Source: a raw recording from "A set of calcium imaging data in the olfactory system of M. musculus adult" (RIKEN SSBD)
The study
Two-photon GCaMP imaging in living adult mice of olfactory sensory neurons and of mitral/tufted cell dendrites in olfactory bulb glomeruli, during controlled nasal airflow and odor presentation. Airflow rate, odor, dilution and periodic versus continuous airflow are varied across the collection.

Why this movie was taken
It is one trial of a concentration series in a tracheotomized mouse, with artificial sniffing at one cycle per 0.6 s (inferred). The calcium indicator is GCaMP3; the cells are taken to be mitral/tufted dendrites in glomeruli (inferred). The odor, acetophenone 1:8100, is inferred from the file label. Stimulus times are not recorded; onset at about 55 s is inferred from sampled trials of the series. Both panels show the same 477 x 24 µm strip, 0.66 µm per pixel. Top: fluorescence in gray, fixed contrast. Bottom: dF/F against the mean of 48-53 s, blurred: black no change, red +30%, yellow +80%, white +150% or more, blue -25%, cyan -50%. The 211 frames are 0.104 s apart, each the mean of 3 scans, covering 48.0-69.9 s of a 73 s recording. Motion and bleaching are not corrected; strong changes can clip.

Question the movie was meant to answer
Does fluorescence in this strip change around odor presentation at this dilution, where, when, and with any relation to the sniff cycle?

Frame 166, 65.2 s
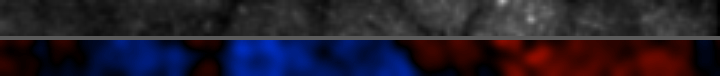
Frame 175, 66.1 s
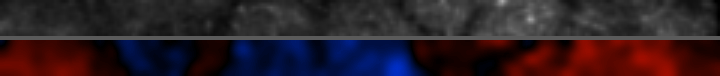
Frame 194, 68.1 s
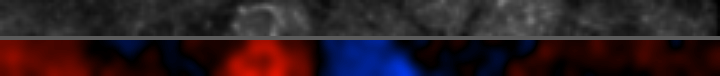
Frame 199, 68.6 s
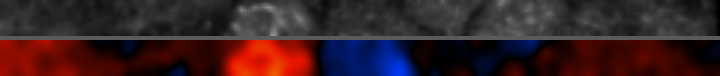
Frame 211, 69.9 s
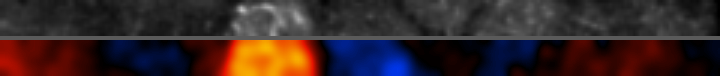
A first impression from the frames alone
One glomerulus re-activates alone, about 3-7 s after the odor drive ends, in steps close to the sniff period. Seen: this unit goes from about 9% below rest at 66.5 s to 55-60% above it by 69.4 s, in steps about one sniff apart, while both neighbours stay near or below rest. It fills the anatomical outline of the unit, and the movie ends before it falls. Four other units responded to the odor and show nothing similar. The unit also had the largest resting event, at 56.1 s, so it may be intrinsically excitable. Inference: rebound after inhibition, external tufted cell bursting or recurrent glomerular excitation, ratcheted up by airflow input on each sniff because calcium and GCaMP3 do not clear between sniffs. A delayed glomerulus-specific after-response would be a form of odor memory in the bulb. My earlier comparison with the 1:300 trial found no recurrence, so it could be spontaneous.

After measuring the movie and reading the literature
One odor unit re-lights alone after the odor
In one trial, a single glomerulus of a mouse olfactory bulb went quiet after an odor and then lit up again by itself over about four seconds, some of its parts before others, but this did not happen in the one other trial available, so a link to the odor is unproven.

What cannot be tested comes first. This is one event in one glomerulus in one of two trials. There are no blanks, no repeat at this dose and nothing after 69.9 s. The one comparison, a stronger dose, shows no such event for 8.6 s after the odor. A causal link to the odor is therefore unproven.

Glomeruli are the input units of the olfactory bulb, where mitral and tufted dendrites meet sensory axons. Five measured units brighten when odor arrives at 57 s and decline when it ends near 63 s. One of the five then falls to a quarter below rest, climbs for about four seconds to roughly twice rest, and stays there to the last frame (display-scaled intensity). Its largest rise after the odor is 1.28 times rest; no other region exceeds 0.19. The strip does not move, frames do not repeat, pixels are not at the black floor and the change stops at the unit's edges. Averaging three scans cannot create this. The observation is confirmed.

The climb is paced by sniffs, with modest evidence: p=0.005-0.006 for power at the sniff frequency and about 0.03 for phase, over eight sniffs. The proposed ratchet fails. The signal clears in about 0.4 s, so equal inputs would level off early, and the increments grow instead. Whether the growth is internal or follows a growing input is untested.

The rise is also uneven inside the unit. Across 40 blocks not chosen by timing, half-rise runs from 67.7 to 69.0 s, and spots chosen from the other movie differ by 0.8 s. Early and late increment maps barely agree although each is reproducible. But this order does not match the order in the odor response, and the unit's slow odor decline is also uneven. Different sister cells are a possible reason, not a shown one.

The unit already differed before this odor: brighter, following sniffs twice as strongly, with a 27% event at 56.1 s. Two other suppressed units did not rebound. I favor a state-dependent, sniff-paced burst (about 0.55) over an odor rebound (0.25) or renewed input to this receptor (0.15), noting that a region at the far left also drifts upward in both movies.

Slow, breathing-entrained mitral bursts, often triggered by odor, are known in anesthetized rats (PMC4254087). Persistent glomerular after-responses in mice are known too, but inverted (PMC13066794). What remains new is seeing one glomerulus build up in parts. The source paper was not available. It is a new case of a known kind.

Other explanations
1. Odor-triggered rebound from post-odor suppression, about 0.25. For: deeper undershoot here (-22%) than at 1:300 (-8%), then the rise. Against: 0 of 1 recurrence; B (both trials) and D (this trial) undershoot by 17-24% without rebounding. Depth may reflect the higher rest level; dose dependence is untested.

2. Ratchet from equal sniff inputs because calcium and GCaMP3 do not clear (first reader), about 0.03. Against: 0.4 s decay and growing increments. Sniff pacing itself survives.

3. Growing sensory input to this receptor (residual or ambient odor, airflow), about 0.15. For: region A drifts up. Against: A does so in both movies; G's sniff response is steady or falling and no other odor-excited unit rises. Not excluded; it could also give growing increments.

4. Motion, focus, bleaching or display artefact, about 0.02. Against: checks. No reference channel exists.

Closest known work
Nearest: PMC4254087 (opened). Rat mitral cells under urethane fire prolonged spontaneous bursts, mostly entrained to breathing; an excitatory odor in a silent period often triggers one; adjacent cells burst asynchronously. Same: slow, breathing-paced activity out of step between elements. Differs: single-cell spikes in rat, bursts typically over 100 s. Left as new: one glomerulus imaged while it builds up, with parts rising up to about 1.2 s apart.

PMC13066794 (opened): mouse glomerular OFF responses persist and are anticorrelated with ON responses. Differs: here a strongly odor-excited glomerulus re-excites seconds later, once.

PMC3610170 (opened): odor offset can give apparent responses when awake mice sniff in bursts. Differs: sniffing here is steady at 0.60 s.

PMC5890244 (opened): sister cells of one glomerulus respond to odors with different timing. Differs: odor-evoked spikes, not an after-event.

PMC13116878 (opened): basal glomerular activity depends on airflow and brain state. Differs: stable maps, similar activity within a glomerulus.

PMC8664379 (abstract only): limited recurrent excitation within glomeruli; weighs against a simple recurrent mechanism.

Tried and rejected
Against or inconclusive:
- No recurrence in 1 of 1 other trial.
- The arch and late sets (half-rise 67.82 and 68.65 s) were chosen from the rise itself, so that lag is selected. The unselected grid and other-movie spots replace it.
- Late order does not match block order in the odor rise or fall in either movie (r -0.12 to 0.15; the 1:300 rise had no spread), so there is no support for fixed early and late groups. C's blocks also spread by 1.1 s in the slow odor fall of this trial, so timing differences inside this unit are not unique to the late event.
- Sniff phase: the eighth sniff is off (0.82) and p is only about 0.03; sniff frequency explains 0.12 of C's filtered late variance.
- The 56.1 s map is too noisy to match (split-half 0.54); the resting sniff map favors the arch only slightly (0.68 versus 0.58).
- F's decay fit failed in the other movie, and C's there gave 0.94 s on a tiny amplitude; neither is used.
- Registration in the other movie's 60-62 s window jumped to 88 px, a failure caused by the odor pattern.

Processing: each frame averages 3 scans (0.104 s) and the gray is lightly smoothed. Neither can make a 4-s rise in one unit or second-long timing differences; smoothing would blur them. Black-level subtraction inflates percentages but not the order of times. The excerpt ends at 69.9 s, so the event's end and duration are unknown.

